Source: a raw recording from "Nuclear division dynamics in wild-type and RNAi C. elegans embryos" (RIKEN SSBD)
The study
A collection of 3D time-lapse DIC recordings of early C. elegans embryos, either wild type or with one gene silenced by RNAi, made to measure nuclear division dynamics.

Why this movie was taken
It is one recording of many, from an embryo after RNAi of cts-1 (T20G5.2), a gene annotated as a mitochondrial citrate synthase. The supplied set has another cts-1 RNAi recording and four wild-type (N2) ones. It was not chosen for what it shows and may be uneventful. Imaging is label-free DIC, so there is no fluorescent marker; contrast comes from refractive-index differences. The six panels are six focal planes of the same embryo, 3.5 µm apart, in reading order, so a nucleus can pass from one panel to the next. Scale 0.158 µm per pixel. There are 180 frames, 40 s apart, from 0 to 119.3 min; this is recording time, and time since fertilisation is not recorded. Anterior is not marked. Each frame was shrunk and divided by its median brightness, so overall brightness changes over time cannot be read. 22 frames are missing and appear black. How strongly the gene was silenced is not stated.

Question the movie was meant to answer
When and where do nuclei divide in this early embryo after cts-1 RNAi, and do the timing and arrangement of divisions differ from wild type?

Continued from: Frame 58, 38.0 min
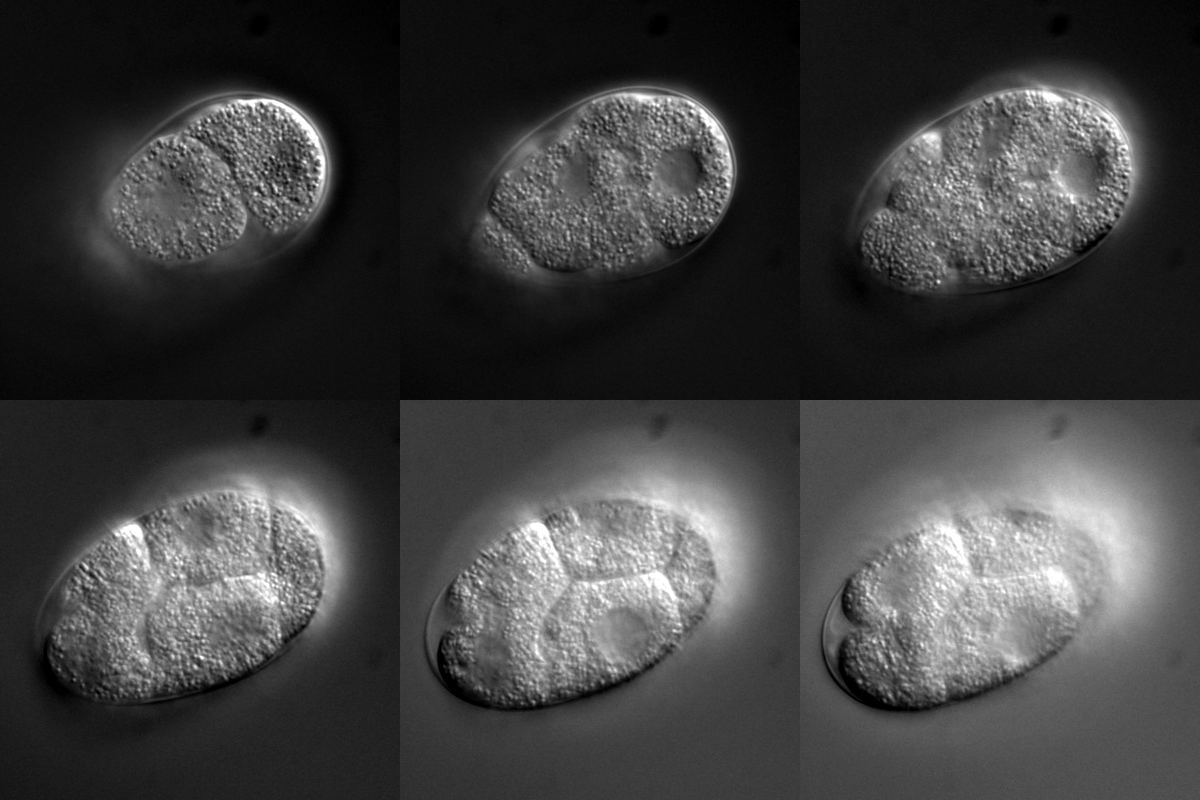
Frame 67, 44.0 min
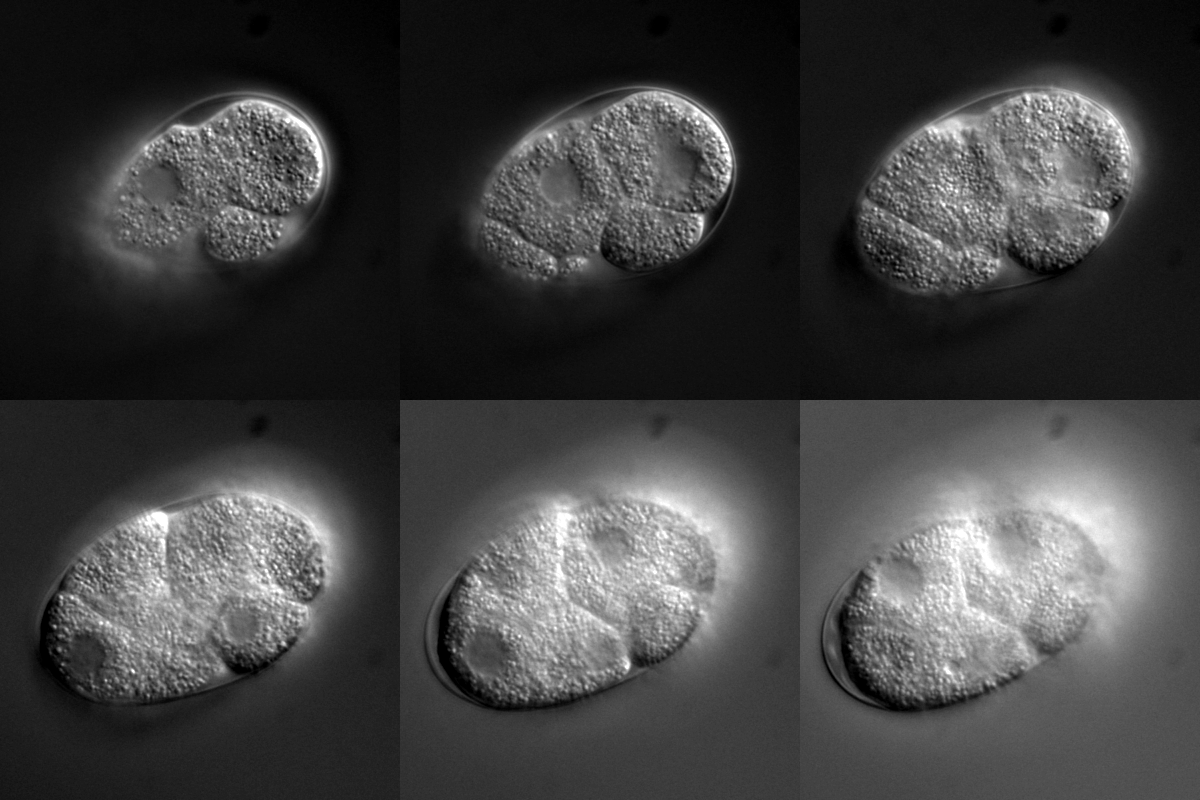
The AB daughters finish cleaving and return to interphase, then EMS divides, leaving seven cells with P2 last. In ABa, paired nuclei re-form on either side of the anterior cleft by 41.3 min; the cleft then flattens as the sisters relax against each other. ABp's daughter nuclei appear far apart in depth, one shallow and one deep and dorsal, confirming the depth-tilted axis suspected earlier.

EMS loses its clear nuclear outline by about 40 min, elongates toward P2, and has a ventral notch by 42.0 min. By 44.0 min a complete boundary separates a small posterior cell with a round nucleus, probably E, from the more anterior MS. In wild type, P2's Wnt and MOM-5/Src signalling orients this spindle and specifies E as gut; that signalling is not visible here.

P2 has rounded up, and its sharp nucleus at 42.0 min becomes an elongated clear zone by 44.0 min, probably an early spindle. The order AB daughters, EMS, P2 is preserved, with no clear cts-1 delay.

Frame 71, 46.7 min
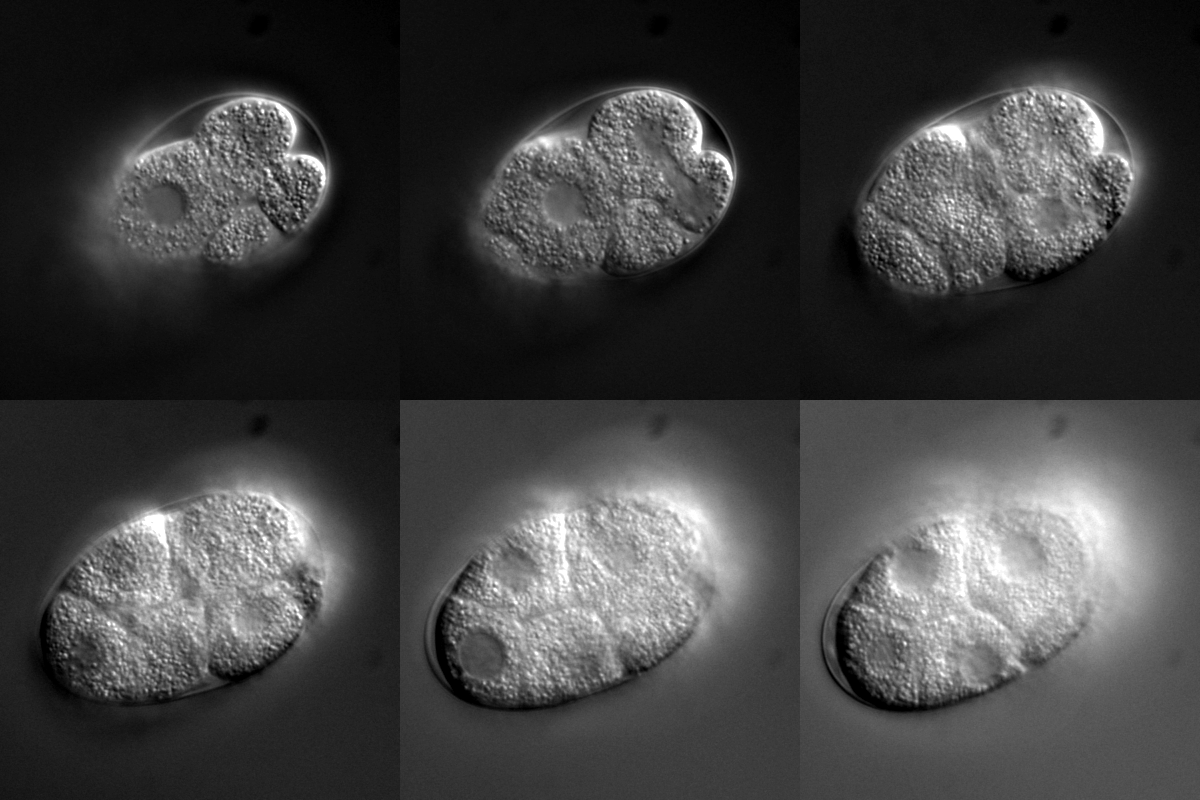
P2 is dividing into C and P3, taking the embryo to the eight-cell stage. Its granule-poor spindle zone stretches into a long oblique band. By 46.0 min the posterior cortex has a notch, and by 46.7 min it has deepened into a cleft that sets off a small lobe beside E from a larger dorsal one. A clear band still joins them in the second plane, probably spindle midzone, so separation is not yet shown to be complete.

The small cell touching E is probably P3 and the larger one C. That matches wild type, where P2 reverses the germline polarity so the germline daughter stays next to the gut precursor. E's border arches into the side opposite the notch, probably filling space as P2 constricts.

The AB daughters' descendants, MS and E show rounded interphase nuclei; MS's is now clearest one plane deeper. P2 cleaves about eight minutes after the AB daughters, keeping the normal order, without an obvious cts-1 delay.

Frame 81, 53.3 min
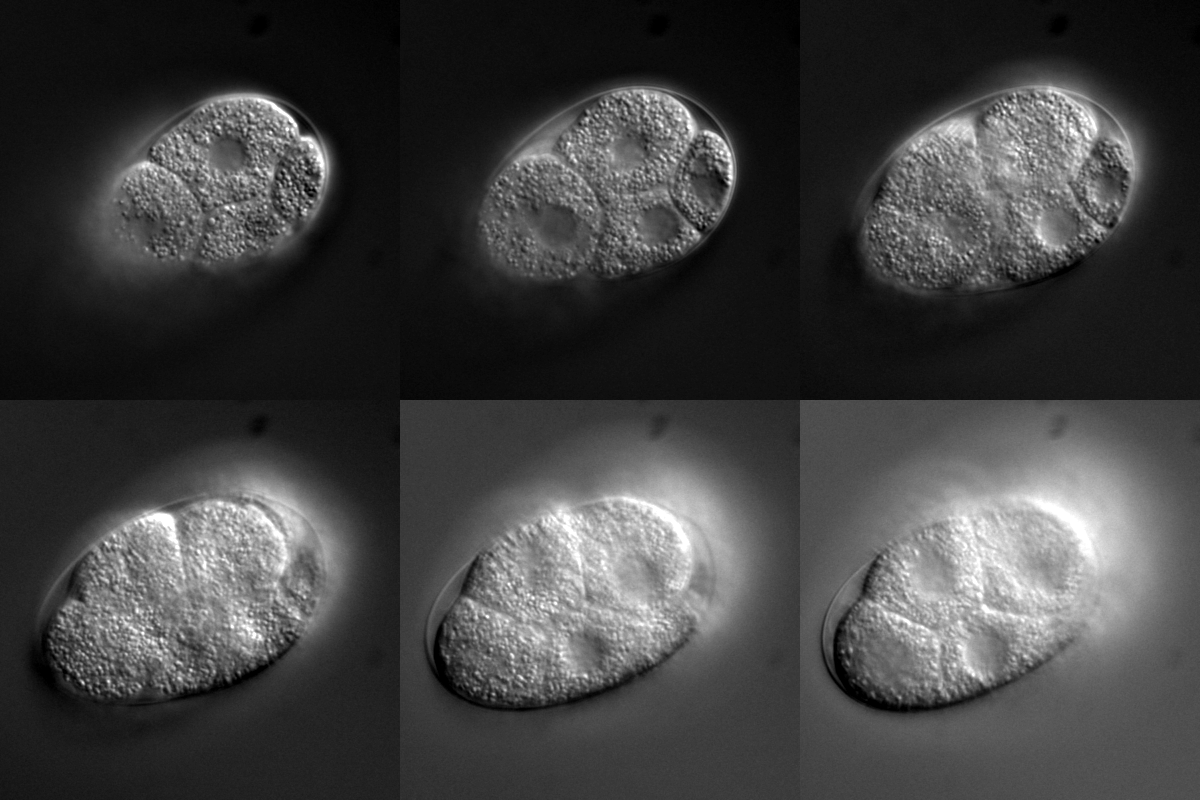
P2 completes division, and the eight-cell embryo passes through interphase before its AB cells begin the next mitosis. By 48.0 min a continuous boundary encloses P3, so the midzone bridge has closed across the visible planes. C's nucleus re-forms by 50.0 min and P3's is distinct by about 51 min, while C spreads along the dorsal shell and the notches beside it shallow, probably through falling cortical tension and adhesion.

Cells also shift in depth. The more ventral ABa daughter's nucleus sinks about a plane, and the shallow ABp daughter's moves anteriorly as its cell fills the space above. Crowding within the shell could cause this.

By 53.3 min that ABa daughter's nucleus is a broad, poorly bounded clear zone, suggesting envelope breakdown, and the shallow ABp daughter's is also losing its outline. E and MS keep clear nuclei. Mitotic entry about 15 minutes after the AB-daughter divisions, ahead of E and MS, fits the wild-type sequence and gives no clear cts-1 delay.

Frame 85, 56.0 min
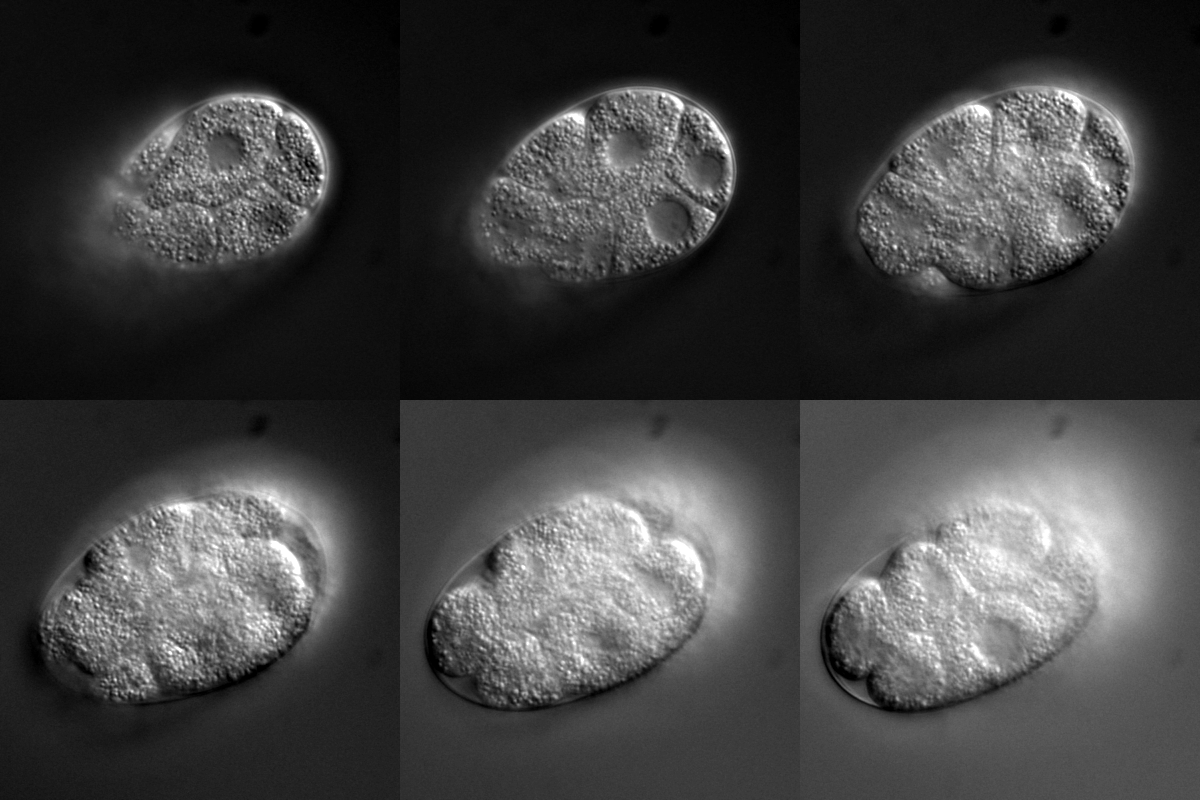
All four AB granddaughters are going through mitosis nearly together, taking the embryo toward twelve cells. In the shallow ABp daughter the nuclear clear zone disperses by about 54.7 min and becomes an elongated band at 55.3 min, probably spindle. In the deep one, a cleft splits the smooth posterior-dorsal edge into two lobes by 56.0 min. The ventral ABa daughter gains an anterior notch at 55.3 min that deepens, a likely furrow. The dorsal one also changes shape, but its furrow is less certain. Shared AB inheritance probably keeps their cycles synchronous.

C, E and P3 keep distinct nuclei, and MS probably does too. E's nucleus becomes sharpest one plane shallower while C's comes into focus one plane deeper. These opposite shifts rule out simple focus drift, so elongating, rounding AB cells are probably pushing their neighbours.

Cleavage comes roughly 17–18 minutes after the AB-daughter round, against about 14–16 minutes in the N2 recordings. The divisions stay synchronous and in order, but this is the second AB cycle in a row to run a minute or more long.

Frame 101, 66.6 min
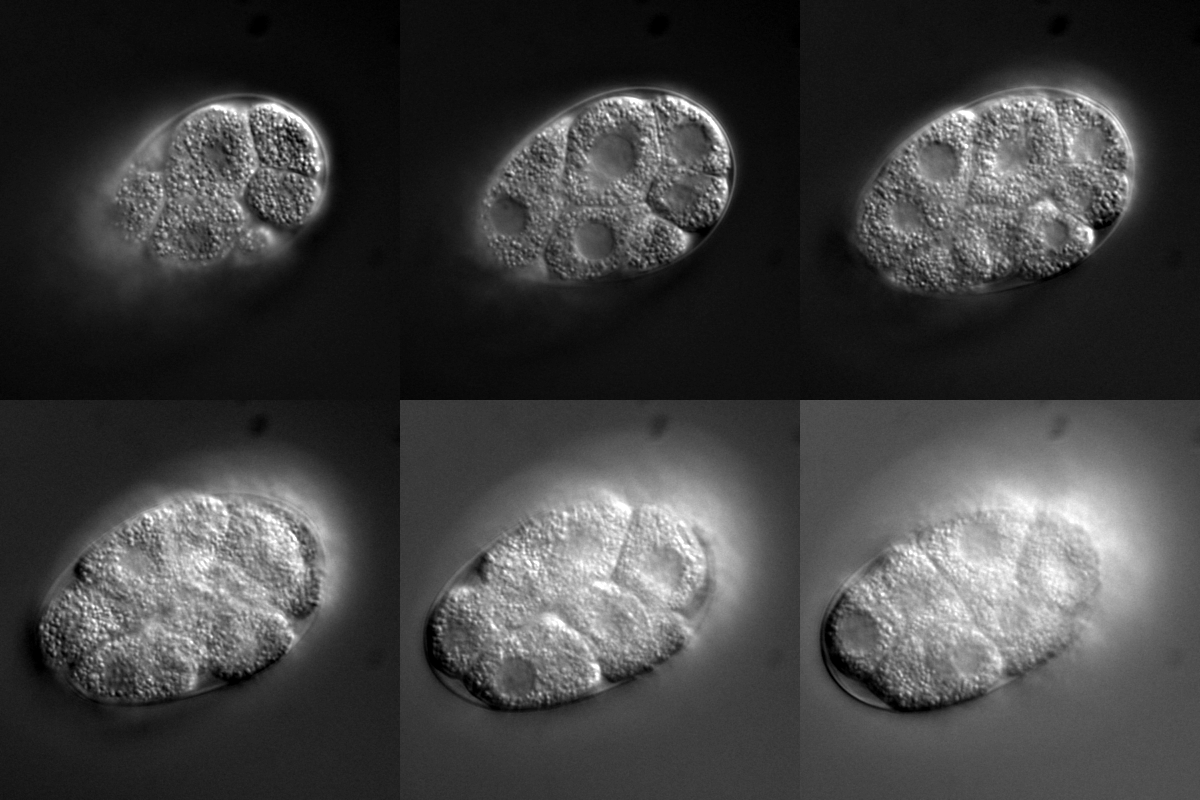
The AB descendants return to interphase, then the endomesoderm divides. Paired nuclei re-form across the anterior-ventral cleft by 58.0 min and enlarge by 59.3 min, confirming that furrow as cytokinesis. Other AB-derived nuclei round up by 66.6 min, though I cannot assign all eight.

E's large nucleus persists to 61.3 min and loses its outline by 63.3 min. A granule-poor band and a deep notch at 64.0–64.6 min precede a small, rounded ventral cell with a small nucleus at 66.6 min. That fits a newly formed E daughter; its sister lies in the two shallowest planes, tucked in beside P3. New ventral clefts in deeper planes suggest MS divides almost simultaneously. C and P3 have not divided: C keeps its large dorsal nucleus, and P3 keeps a distinct nucleus at the posterior cortex throughout.

E divides roughly 22 minutes after EMS and eight to nine after the AB cells. This lag lets lineages diverge, and the order matches wild type. The E cycle is longer than the roughly 19 minutes I estimate in one N2 recording, so the slight lengthening is probably not confined to AB.

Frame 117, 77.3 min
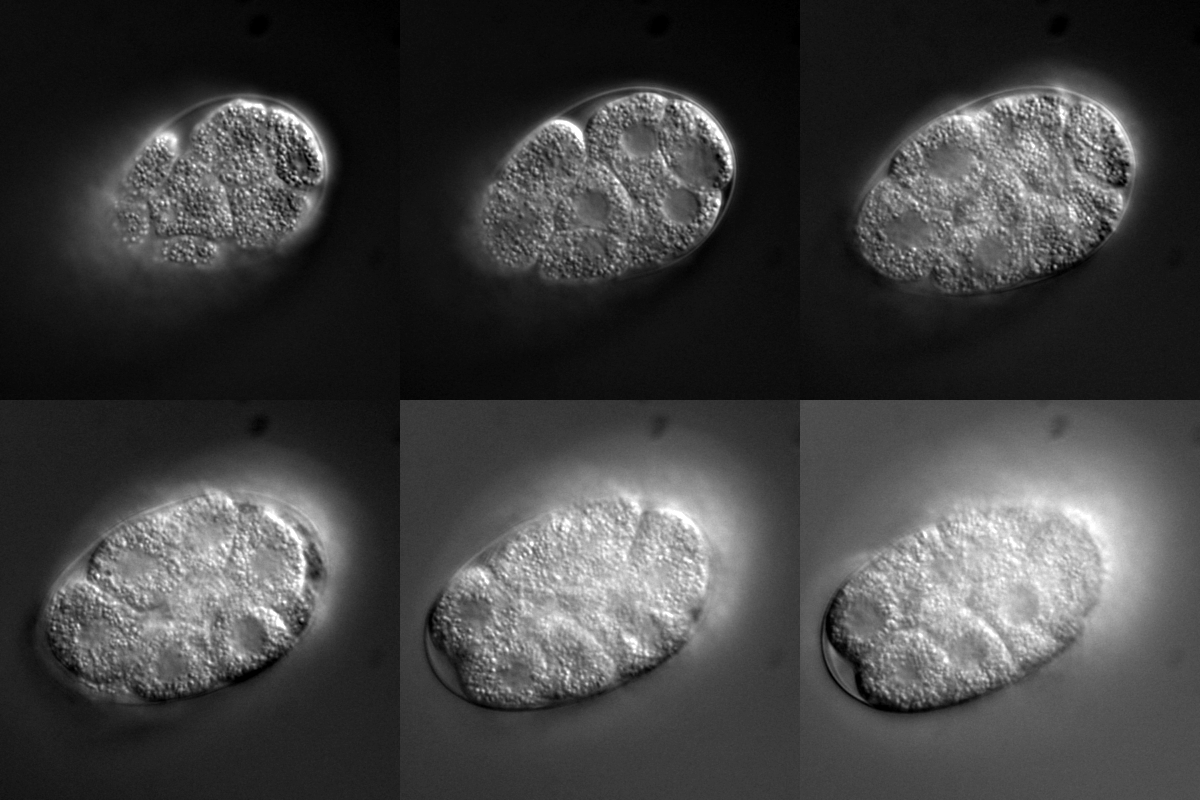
C divides while the AB descendants finish interphase, and then the AB cells and P3 begin their next mitosis. C's large dorsal nucleus blurs at 69.3–70.0 min and a clear spindle zone replaces it. The cell bulges, a dorsal notch opens at 70.7–72.0 min, and a cleft then separates two lobes in the shallow planes. By 74.0 min a round nucleus is visible in each daughter, one dorsal-posterior and one more central.

From 75.3 to 77.3 min several anterior nuclei lose their crisp edges nearly together, suggesting envelope breakdown, and new shallow clefts are likely early furrows. P3's nucleus, large at the posterior cortex until 75.3 min, gives way to a clear zone by 76.7 min, so it is entering mitosis too. AB entry comes about 22 minutes after the previous one. Some lengthening is normal, but in the four N2 recordings this AB cycle takes only about 17–19 minutes, so these cells are running late.

The probable E daughter's nucleus enlarges about a plane deeper while posterior nuclei hold their focus, so neighbours probably displace it. It remains peripheral, with no clear gastrulation.

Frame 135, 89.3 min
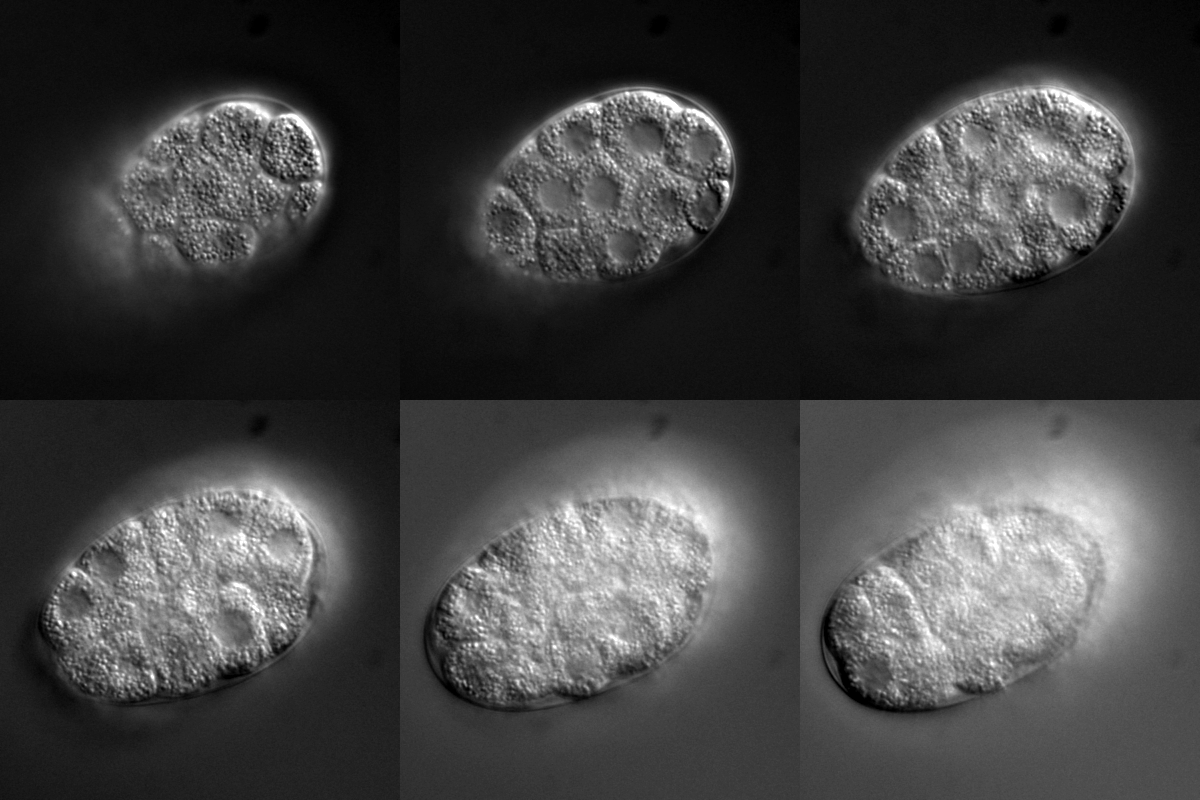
The AB descendants complete their next mitosis and return to interphase, a round that in wild type yields 16 AB cells. Their hazy anterior clear zones disperse by 79.3 min as clefts cut between smaller cells. Small round nuclei form by 81.3 min and enlarge through 89.3 min, consistent with nuclear import and DNA replication. Cleavage follows the previous AB round by roughly 23 minutes. The N2 recordings take about 17–19 minutes for this cycle, so the AB lineage is now clearly slower than wild type.

At the posterior end P3 divides: its spindle zone is stretched along the cortex at 79.3 min, a notch appears by 80.7–81.3 min, and two nucleated cells sit there by 85.3 min. The smaller one, with the smaller nucleus, is probably P4 and the larger D.

Two neighbouring posterior nuclei stay intact and grow very large, as expected of E daughters with a long cycle. The one beneath the new P3 daughters moves about a plane deeper between 78.7 and 81 min, perhaps beginning gastrulation, though crowding could displace it. A deep ventral nucleus fades after 85.3 min, possibly an MS descendant entering mitosis. The division order is normal; only the pace has slipped.

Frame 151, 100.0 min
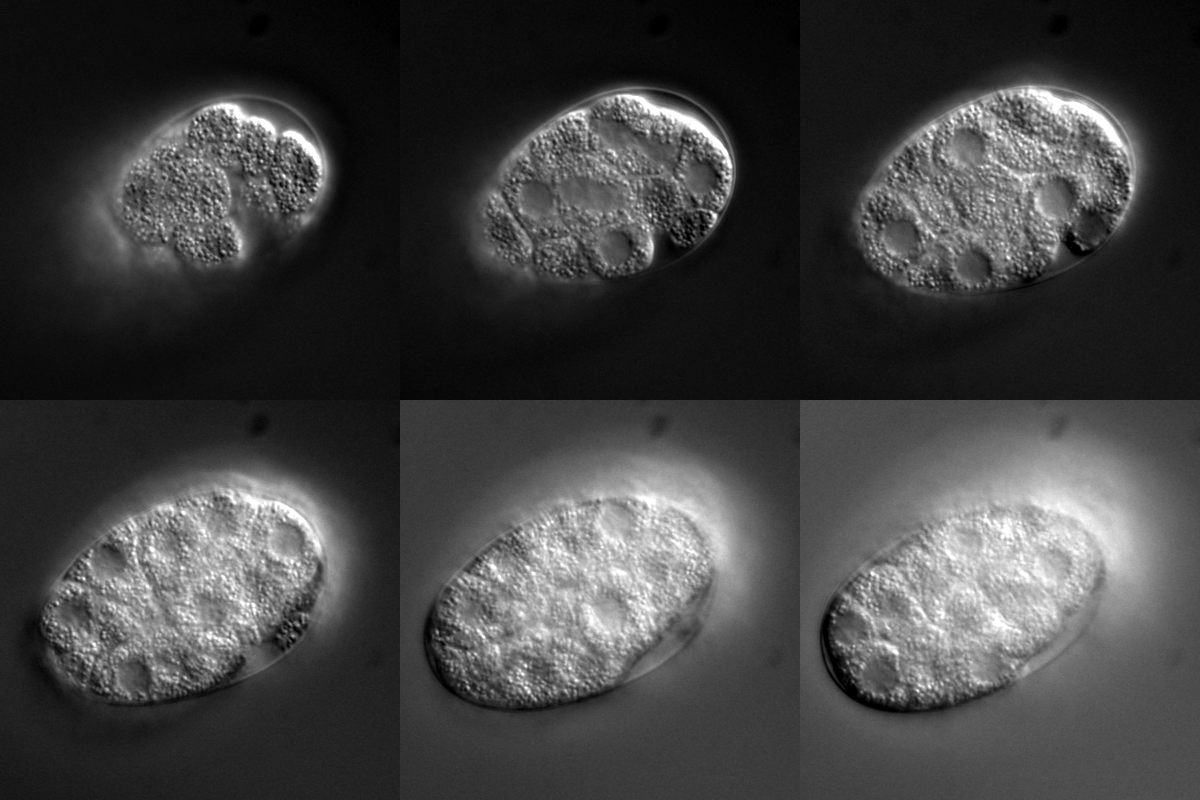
The E daughters are probably beginning gastrulation. Between 92.6 and 94.6 min a hollow opens at the posterior-ventral surface in the shallowest plane, and by 98–100 min it is wide. The deeper of the two large nuclei moves from sharp focus in the fourth plane to the fifth and slightly toward the embryo's middle. Its sister, which had already sunk a plane, now stays in the third, below the hollow. A small posterior cell, probably P4, comes to lie beside it, its nucleus moving from the second plane to the third.

In wild type, myosin II constricts the E cells' outer surfaces, drawing them inward while neighbours close over. Both nuclei remain intact about 35 minutes after E divided, fitting the pause that lets them ingress before dividing. Cell rounding or compaction could also open the hollow, and closure is not seen.

The two C daughters enter mitosis: the dorsal one's nucleus stretches into a blurred clear zone by 97–98 min and the central one's by 100 min, about 26–28 minutes after C divided. The anterior AB-derived nuclei stay sharp, so the AB lineage has not yet begun its next round, some 21 minutes after the last one.

